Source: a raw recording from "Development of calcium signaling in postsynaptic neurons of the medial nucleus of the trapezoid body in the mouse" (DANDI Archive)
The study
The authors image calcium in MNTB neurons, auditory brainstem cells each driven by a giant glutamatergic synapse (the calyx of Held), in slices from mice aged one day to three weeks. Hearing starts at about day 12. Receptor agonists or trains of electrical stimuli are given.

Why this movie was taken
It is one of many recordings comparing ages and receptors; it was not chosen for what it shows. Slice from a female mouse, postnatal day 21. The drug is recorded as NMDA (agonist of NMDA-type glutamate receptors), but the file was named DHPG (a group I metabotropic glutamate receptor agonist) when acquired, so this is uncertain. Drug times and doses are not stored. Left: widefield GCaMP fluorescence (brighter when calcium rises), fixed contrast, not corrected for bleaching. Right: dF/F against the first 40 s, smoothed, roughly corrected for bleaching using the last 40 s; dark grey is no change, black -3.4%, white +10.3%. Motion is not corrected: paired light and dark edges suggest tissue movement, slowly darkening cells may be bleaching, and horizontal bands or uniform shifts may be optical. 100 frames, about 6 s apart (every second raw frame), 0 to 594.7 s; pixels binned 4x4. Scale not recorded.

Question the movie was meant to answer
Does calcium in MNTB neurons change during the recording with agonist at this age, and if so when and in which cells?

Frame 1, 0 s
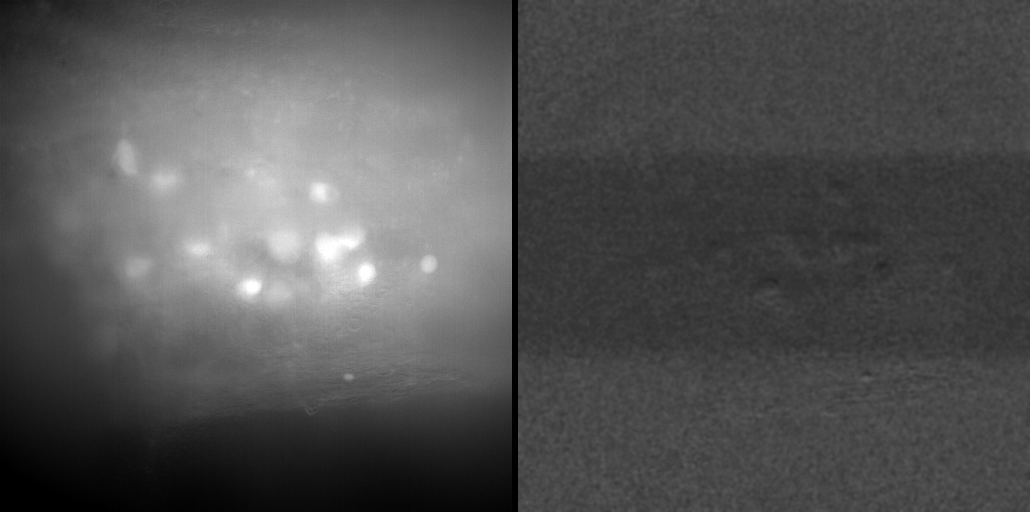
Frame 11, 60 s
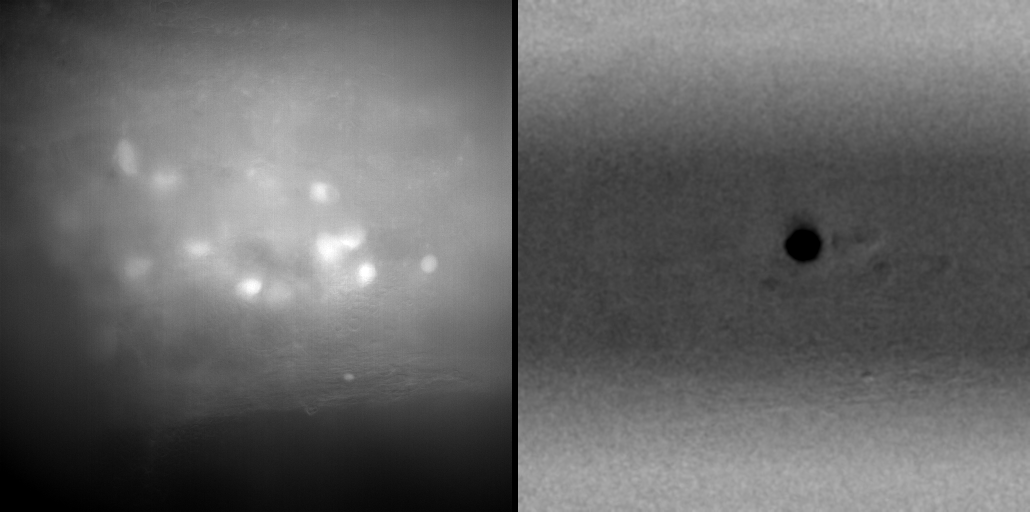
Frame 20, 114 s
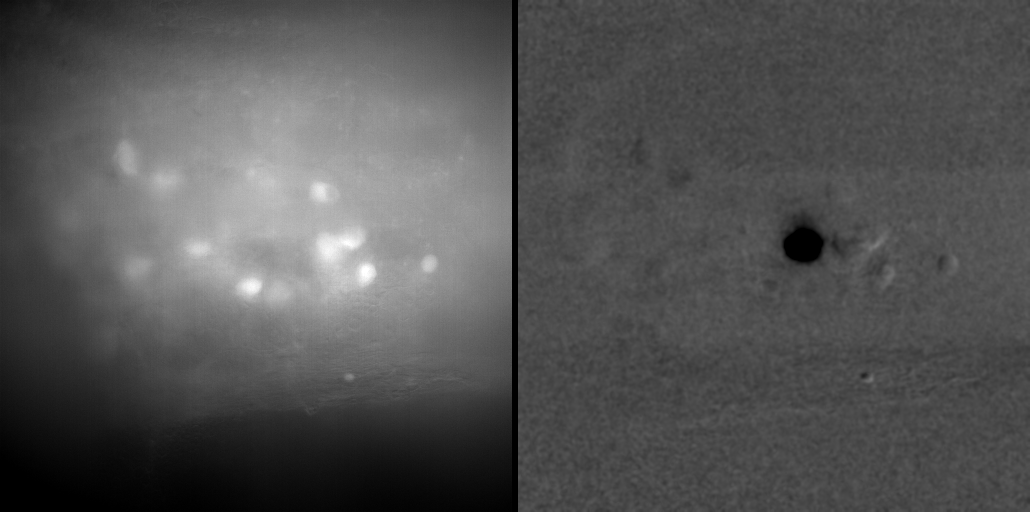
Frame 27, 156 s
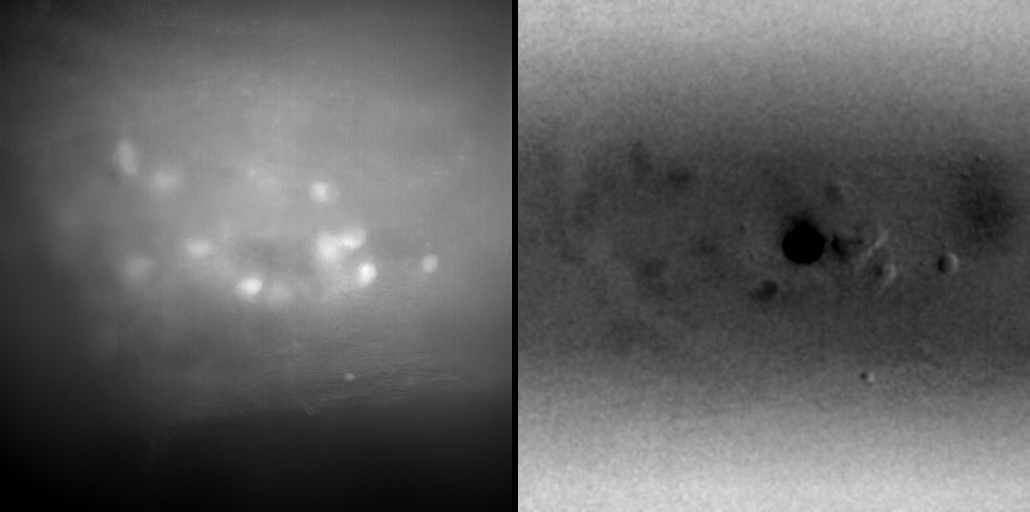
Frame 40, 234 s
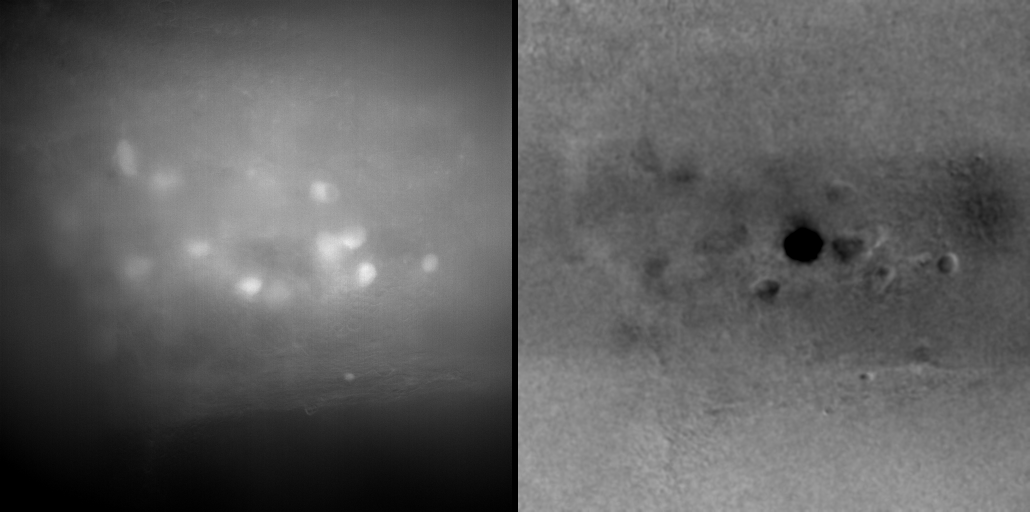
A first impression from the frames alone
One MNTB neuron abruptly loses nearly all its GCaMP signal along an exponential course. Seen: the soma is flat, dims slightly at 42 s, is a filled dark disc by 48 s and is near neuropil level by about 100 s (notes: time constant about 17 s). It never recovers and has no matching bright side. Established: bleaching is gradual and shared, while a hole in the membrane drains soluble protein roughly exponentially. Inference: sudden membrane failure in a calcium-loaded or injured cell, caught from onset. A lasting fall from high calcium is not excluded. The onset precedes any other sign of change in the slice, so a drug trigger is unsupported.

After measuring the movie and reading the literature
Some slice neurons suddenly go dark for good
In a mouse brainstem slice, one cell glowing steadily with a calcium sensor suddenly lost its visible glow in about half a minute and did not recover within the recording; six of 229 bright spots in six recordings did this sharply and a seventh more slowly, perhaps because injured cells leaked, which was not tested.

The cause cannot be settled from these files. The tests that would show protein leaving the cell (tdTomato, propidium iodide, full-resolution 3 s frames) are not available, so membrane failure remains an inference.

The observation itself is real. In a P21 slice one large soma holds steady brightness for seven frames, begins to fade at about 42 s and has lost its excess over the surround by about 72 s, with no recovery in nine minutes. The course is a sharp-cornered exponential, tau about 17.7 s (15-18 s with other surrounds). The field moved by no more than 0.15 px and the lost light does not blur outward, though the remaining light changes shape somewhat during the fall. No flash or swelling preceded it at 6 s sampling.

It is uncommon but not unique. Of 229 automatically found bright spots in six movies, six were lost sharply and one more slowly: two in this movie, three in rec_16244290 and two in rec_16244269. None was counted in the other three movies. Three spots in the P8 movie also passed the numeric rule; I rejected them because they dim gradually while their surround brightens. The slow cell in this movie is the weakest case counted. Onsets within a movie are about a minute or more apart.

Membrane failure with drainage of the sensor is the best explanation at about 60%. An exponential beats a logistic and a ramp in all seven, narrowly in one, and none recovers. Against it, falling calcium or acid quenching could look the same, three of seven keep 16-37% of their contrast, no halo was found, and one cell brightens before falling. On assumed scale and diffusion, one opening would need a radius of 2-5 um, so a small pore is unlikely. No trigger can be assigned, because drug times are not stored.

Binning, frame-skipping and 8-bit display cannot produce a loss confined to single somata, and the effect is in the uncorrected left panel, but they could hide brief events.

Nothing read in the source paper describes cells that vanish. The nearest opened work uses disappearance of fluorophore emission as a marker of neuronal death over hours to days (PMC12034461), and injured GCaMP-filled neurons in acute slices are known (PMC11232372). What is left as new is the second-scale timing in MNTB slices. Such cells would be best kept out of averaged responses, and a paired red recording would decide the mechanism.

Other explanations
1. Fall from sustained high calcium to a low level with protein retained: about 25%. For: GCaMP6f is dim at low calcium (established), clearance over tens of seconds is plausible, 3 of 7 keep residue, and one cell brightens just before its fall. Against: sharp corner and no recovery in 7 of 7; an ordinary transient in rec_16244269 (280,286) has a different rise and fall. Decided by whether tdTomato stays; not testable here.
2. Acid or chemical quenching of the fluorophore in a dying cell: about 12%. Not testable here.
3. Focus change or displacement of the cell: about 2%. Against: no shift, no blurring of the lost light.
4. Bleaching, lamp or display artefact: about 1%. Against: local to one cell at a time and present in the uncorrected left panel.
Trigger (a separate question): agonist, slice injury and light are all untested, since drug times are not stored. One P8 movie without a counted case is too little to argue against the agonist.

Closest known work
Nearest: PMC12034461 (opened): disappearance of transgenic fluorophore emission ('quenching') is used as the marker of neuronal death, in slices and in vivo. Same: permanent loss of a neuron's fluorescent protein. Differs: sampled over hours to days, scored with a calcium-insensitive red protein, no second-scale onset in the passages read.
PMC11232372 (opened): calcium-loaded GCaMP-filled neurons and propidium iodide uptake in acute neonatal cortical slices. Same: injured GCaMP neurons in acute slices. Differs: counts by depth and time, not the moment of loss in the passages read.
PMC8720079 (opened): dextran influx and efflux in dying L929 cells. Same principle; different cells and tracer.
PMC5747524 (opened): Salsa6f, a tdTomato-GCaMP6f fusion reporter, probably the line used here (inferred from the name); would supply the red control.
PMC9313431 (search result only): excitotoxic calcium deregulation, a rise in calcium rather than loss of protein.
Left as new: only the second-scale onset and decay of the loss in cells of MNTB slices.

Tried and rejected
Drift, defocus, saturation, bleaching and lamp flicker as causes. Logistic and ramp courses: worse in 7 of 7, narrowly in one. Pre-fall flash or swelling in the main cell: not seen at 6 s sampling. Halo of escaped protein: not found. Recount with one numeric rule over 229 spots: 10 passed, of which the 3 in the P8 movie were rejected by step size and by eye, a judgement made after seeing them. Earlier weaker hits elsewhere were frame-edge motion or ordinary transients. The main movie's second cell shows a rise after about 50 s that was not used, since its local background may include the first cell. My earlier statement that two of seven cells keep residue is corrected to three. Could the processing have made it? Every second frame, 4x4 binning and 8-bit display cannot create a loss confined to single somata, but they limit timing and could hide brief flashes; the right panel was not relied on, and widefield blur mixes out-of-focus light into amplitudes and residues.

